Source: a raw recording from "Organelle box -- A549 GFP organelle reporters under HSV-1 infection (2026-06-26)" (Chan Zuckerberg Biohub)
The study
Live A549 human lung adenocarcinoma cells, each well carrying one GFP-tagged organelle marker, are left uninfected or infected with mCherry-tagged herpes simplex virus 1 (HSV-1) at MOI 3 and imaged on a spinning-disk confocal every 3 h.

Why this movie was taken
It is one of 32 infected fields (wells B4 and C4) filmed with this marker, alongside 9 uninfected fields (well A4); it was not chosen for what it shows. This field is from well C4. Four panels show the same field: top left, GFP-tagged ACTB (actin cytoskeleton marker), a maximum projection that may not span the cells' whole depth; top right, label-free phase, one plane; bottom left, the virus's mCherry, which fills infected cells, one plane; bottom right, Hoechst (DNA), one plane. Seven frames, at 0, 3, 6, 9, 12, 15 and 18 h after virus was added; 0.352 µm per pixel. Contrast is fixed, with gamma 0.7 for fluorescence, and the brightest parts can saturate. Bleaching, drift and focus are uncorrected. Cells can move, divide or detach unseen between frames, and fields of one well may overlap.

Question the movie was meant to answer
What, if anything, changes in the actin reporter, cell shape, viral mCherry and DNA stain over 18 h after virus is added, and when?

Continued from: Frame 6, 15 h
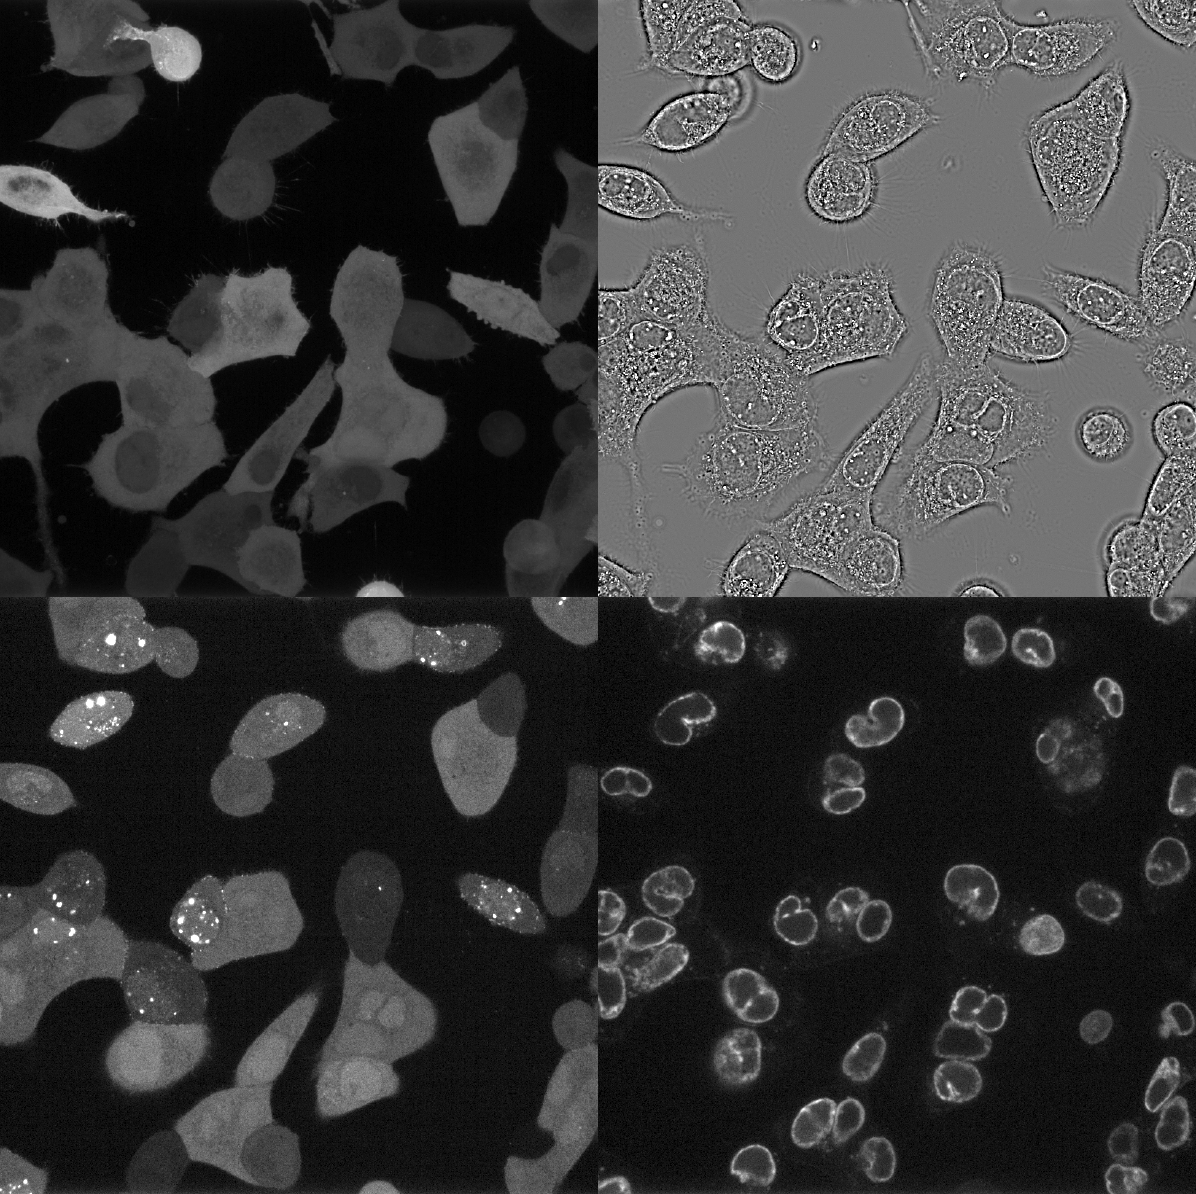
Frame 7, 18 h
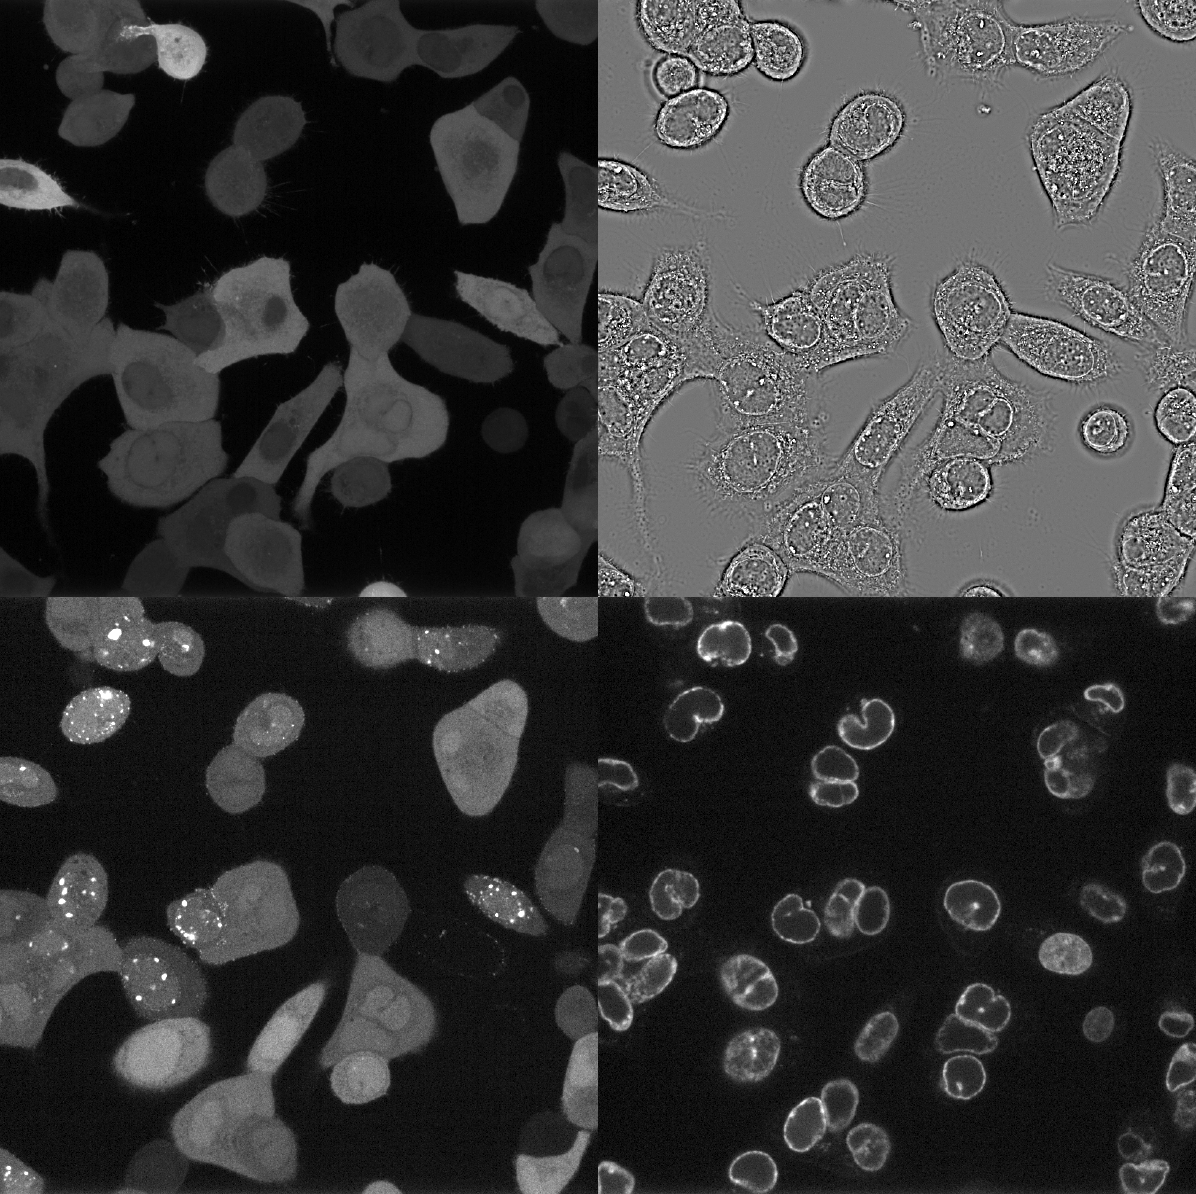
Infection is now advanced, and the adhesion recovery no longer holds everywhere. The upper spread cell of the pair above centre, the upper-left spindle and the lower-centre cell have rounded, while most neighbours stay flat and no obvious stress fibres form. The blurred cell at upper left may not have detached, since a small sphere persists nearby.

The dim partner in the upper-right pair now matches its neighbour in mCherry, and the one in the lower-centre pair has risen from about half to about 70% of its neighbour's level. Actin-reporter differences and visible boundaries remain, so later viral expression catching up is likelier than full fusion, though a narrow pore is possible.

Large puncta continue to accumulate inside Hoechst-rimmed nuclei, clearly in two left-cluster cells, making lysosomes a poor explanation there. They may be nuclear assemblies of viral protein. In other work, some tagged capsid proteins form nuclear aggregates (PMC3432071), but which protein is tagged here is not stated. The lower left-cluster nucleus excludes less actin reporter, perhaps through altered nuclear transport or overlying cytoplasm.

Hollow nuclei persist, with median cross-section now about 217 µm². The oval cell right of centre keeps a filled nucleus and lacks diffuse mCherry, but mCherry specks now dot its edge, possibly particles released by neighbours.

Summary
A549 cells hold their shape by balancing cortical actin tension against adhesion. HSV-1 is known to use the nucleus for timed gene expression and DNA replication. At 0 h most cells were spread, with textured nuclei and no mCherry. By 3 h many had retracted or rounded, leaving thin actin-positive fibres, and some nuclei had Hoechst-bright rims. At 6 h retraction had advanced and the first faint mCherry accompanied hollow nuclei. By 9 h viral expression was widespread, and a few cells had begun to flatten. From 9 to 15 h some infected cells re-spread while mCherry rose, so rounding was neither irreversible nor proportional to reporter level, but cell cover recovered only from about 42% to 48%, far below the initial 80%. Chromatin became increasingly confined to rims and nuclei enlarged, as expected if viral replication compartments, unlabelled here, were growing. By 18 h several cells had rounded again, though most stayed flat. A few cells probably fused, from 6 h in the triangular and upper-right cells and by 9 h in the central cluster, but persistent boundaries elsewhere argue against general fusion.

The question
The movie answers this partly. It clearly shows timing: retraction by 3 h and strong rounding at 6 h; faint mCherry at 6 h, widespread at 9 h and higher through 18 h; Hoechst rims from 3 h, clearly hollow nuclei at 6 h and predominance by 12 h; median nuclear cross-section from about 127 µm² at 9 h to 217 µm² at 18 h. Re-spreading appears mainly at 12 and 15 h. Actin changes mostly follow shape, through retraction fibres and edge protrusions, with no obvious stress fibres; projection and uneven expression limit reading of filament assembly or nuclear actin. Three uninfected fields stayed spread and filled in, from about 44–57% to 81–86% cover, with no mCherry, almost no hollow nuclei, no lasting nuclear enlargement and some dividing cells. So retraction belongs to virus-exposed wells, though its start precedes mCherry and an inoculum effect is not excluded. Three-hour gaps blur onset and cell identity.

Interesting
First, cells re-spread while viral expression rose. Early rounding may be a transient response to infection or to the inoculum. That individual cells recover is clear; the recovery is partial and its cause is unknown. Mock-treated, UV-inactivated-virus and infected wells, imaged every few minutes with a focal-adhesion marker, would separate these.

Second, mCherry is diffuse in some cells but concentrated in large puncta in others, and most large puncta from 9 h onward lie within nuclei. This favours nuclear assembly or aggregation of viral protein over lysosomes, though smaller cytoplasmic puncta remain unexplained. The location is fairly clear, its meaning uncertain. Z-stacks with LAMP1, capsid and ICP8 stains, plus a check of which protein is tagged, would test it.

Third, the oval cell right of centre keeps a filled nucleus and lacks diffuse mCherry, yet it retracted by 9 h and mCherry specks dot its edge at 18 h. It may have escaped or silenced infection and then met particles or debris from neighbours, and its retraction suggests that shape change need not require productive infection. I am moderately sure it lacks productive infection, less sure what the specks are. Longer imaging, ICP4 staining and viral-genome FISH would help.

